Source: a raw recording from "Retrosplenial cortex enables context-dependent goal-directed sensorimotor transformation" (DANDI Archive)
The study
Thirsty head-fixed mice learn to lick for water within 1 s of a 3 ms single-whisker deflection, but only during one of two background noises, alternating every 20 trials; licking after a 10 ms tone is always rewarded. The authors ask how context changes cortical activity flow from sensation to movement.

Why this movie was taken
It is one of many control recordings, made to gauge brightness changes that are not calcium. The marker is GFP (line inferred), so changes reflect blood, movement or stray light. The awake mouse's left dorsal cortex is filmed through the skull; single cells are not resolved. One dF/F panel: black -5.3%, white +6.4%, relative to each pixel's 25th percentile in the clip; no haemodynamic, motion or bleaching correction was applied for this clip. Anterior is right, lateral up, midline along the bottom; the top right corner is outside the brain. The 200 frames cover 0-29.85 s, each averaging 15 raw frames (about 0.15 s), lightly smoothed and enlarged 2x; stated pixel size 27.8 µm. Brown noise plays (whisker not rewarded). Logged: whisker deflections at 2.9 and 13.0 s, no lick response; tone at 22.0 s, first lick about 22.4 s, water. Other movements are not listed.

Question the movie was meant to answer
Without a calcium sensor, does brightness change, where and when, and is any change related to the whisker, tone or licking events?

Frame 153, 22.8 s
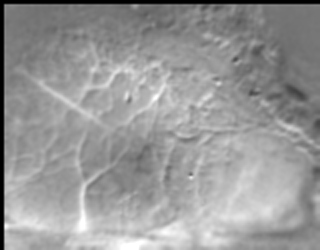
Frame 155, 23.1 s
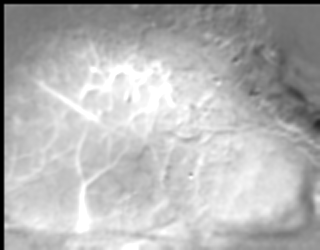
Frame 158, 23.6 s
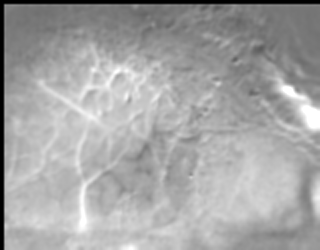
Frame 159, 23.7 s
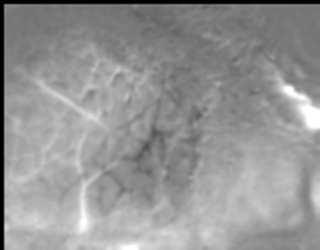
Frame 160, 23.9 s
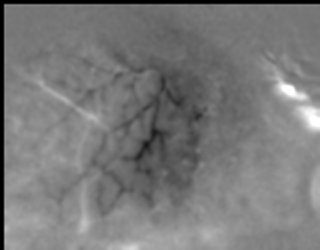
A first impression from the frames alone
Lick-linked filling seems to start in distal medial branches and reach the stem later. Frames: dark branching lines medial to the tree are already faintly present at 22.8-22.9 s, while the stem and posterolateral branches are still bright. At 23.7 s the medial and anterior branches are dark and posterolateral branches are still bright. The lateral stem is dark at 23.9 s and the whole tree at 24.1 s. Known: dilation can start in parenchymal or distal vessels and be conducted upstream along arterial endothelium. Inference: this order would fit a dilation conducted from a local focus back to the feeding artery. The lateral territory also carries the strongest post-lick brightening, and that could hide an equally early darkening of the stem, so the order may be only apparent.

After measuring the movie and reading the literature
Vessels darken after licking; branch order is unreliable
After a licking bout the brain's surface vessels really do darken, but the impression that far branches go first and the trunk last was not repeated in either of two other bouts of the same mouse and may largely come from brain movement and earlier brightness offsets.

The decisive test, registering the raw 10 ms frames before computing dF/F, could not be run here, and two versions of motion correction disagree. The verdict therefore rests mainly on failure to repeat: the medial-loop-before-stem order was found in 1 of 3 measured lick bouts of this mouse (the main one; 0 of 2 others).

When this mouse licks, its cortex first brightens and then darkens strongly, and branching vessels stand out as dark lines. The marker does not sense calcium, and related GFP work reports dimming when vessels widen, so extra blood is the natural reading. That is inferred, not measured.

What the first reader saw is in the pixels. With adjacent tissue subtracted, medial branches are at -0.7 to -0.9% at 22.8 s while the stem and posterolateral branches are +0.8 to +1.0%; the stem is clearly dark only at 23.85 s.

The medial lines appear at 22.2-22.4 s, with the embossed texture of a moving brain and at or before the logged first lick. Medial contrast follows an independent movement index (r about -0.9); stem and lateral branches follow it with opposite sign. The lateral tree was also bright before the tone. One common drop at 23.4 s, added to those offsets, imitates the observed order. A movement fit from the same bout removes the medial lead: stem 23.40, A2 and L1 23.55, loop 23.70 s.

Against this, a movement slope borrowed from the same mouse's other movie leaves the medial loop at about -0.8% at 22.8 s, well before the lateral branches. A genuine early medial change remains possible. Even then the stem is among the earliest segments, not the last, so conduction up to the stem is not supported. Two branches of one junction also differ by almost a second in raw onset.

A looser pattern, antero-medial tissue falling 0.1-0.3 s before posterolateral tissue, holds in 3 of 3 bouts of this mouse but is reversed in the one lick bout of a second mouse. Within the main bout, flanks beside a lateral branch fell before those beside the medial loop. It is not a general claim.

Processing could have produced the impression. The dF/F division turns vessel movement into bright and dark lines, the 25th-percentile reference sets each segment's offset, the display clips lateral white and medial black at the critical frames, and 0.15 s averaging blurs onset.

Upstream dilation is already known in awake mice, and cortical arbors show variable onset order. Nothing new is established. The passages searched in the source paper do not discuss branch timing.

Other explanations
1. Upstream conducted dilation from a medial focus (about 8%). For: raw crossings A2 22.45 and stem 23.71 s over about 0.95-1.9 mm (pixel scale ambiguous after 2x enlargement) would fit published 1.15-2.4 mm/s. Against: onset coincides with movement; A3 disagrees with A2; stem is not last after either motion correction; loop lags stem in 2 of 2 other bouts.
2. Genuine early medial or antero-medial change with different territory latencies, no conduction (about 25%). For: loop darkness survives the borrowed motion slope; antero-medial tissue leads in 3 of 3 PB201 bouts. Against: reversed in PB194's lick bout (0 of 1); loop is late in both other PB201 bouts; L1 flank precedes loop flank in the main bout.
3. Lateral brightening hiding an equally early stem fall (component of the best explanation): L2 is +0.54 at f147 before the lick; white clipping at f155-157.
4. Noise alone: excluded; changes are many times the contrast SD.

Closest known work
Nearest, PMC7481125 (opened in passages): retrograde pial vasodilation in awake mice after whisker stimulation, 1.15 mm/s by OCT angiography, about 1.6 mm/s by intrinsic imaging. Same: upstream spread along pial arteries. Differs: direct diameter, sensory stimulus, no licking movement. Left as new: nothing established.
PMC8270975 (opened in passages): dilation onsets along cortical arbors vary and overlap, without significant order. Same: inconsistent order. Differs: two-photon, single arbors, whisker stimulus.
PMC12119086 (opened in passages): GFP brightness falls as vessels widen; effects vary by region and behaviour; licking and chewing are strong drivers of brain movement. Same: both darkening and confound. Differs: no branch order in the passages read.
PMC6286957 and PMC7935492: search abstracts only, not opened.

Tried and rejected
Raw onset against path length: main bout rho -0.78 and -0.80 at -0.3 and -0.5, gone at -0.7 (-0.17, p 0.61); other bouts -0.25 at -0.3 in bout 1, otherwise +0.21 to +0.50, none significant.
Same-bout motion slope with leave-one-frame-out: no medial lead. Motion slope borrowed from either bout of the other movie: loop lead survives, stem also becomes early. Both are reported because they disagree.
Fraction of final depth at f160 (loop 0.99, D2 1.14, P3 0.54, L1 0.55, L2 0.56): not relied on, since late medial depths are clipped; in the other lick bout 2 L1 (0.59) exceeded the loop (0.35).
Frame-difference maps: clipping imprints false vessel shapes.
By-eye medial-first impression in PB194's lick bout: not borne out by tissue half-fall; vessel contrast there was not traced.
Long pre-bout motion training: output cut off, not used.
Could not be run: registration before dF/F, 10 ms timing, diameter or haemoglobin-wavelength measurement.

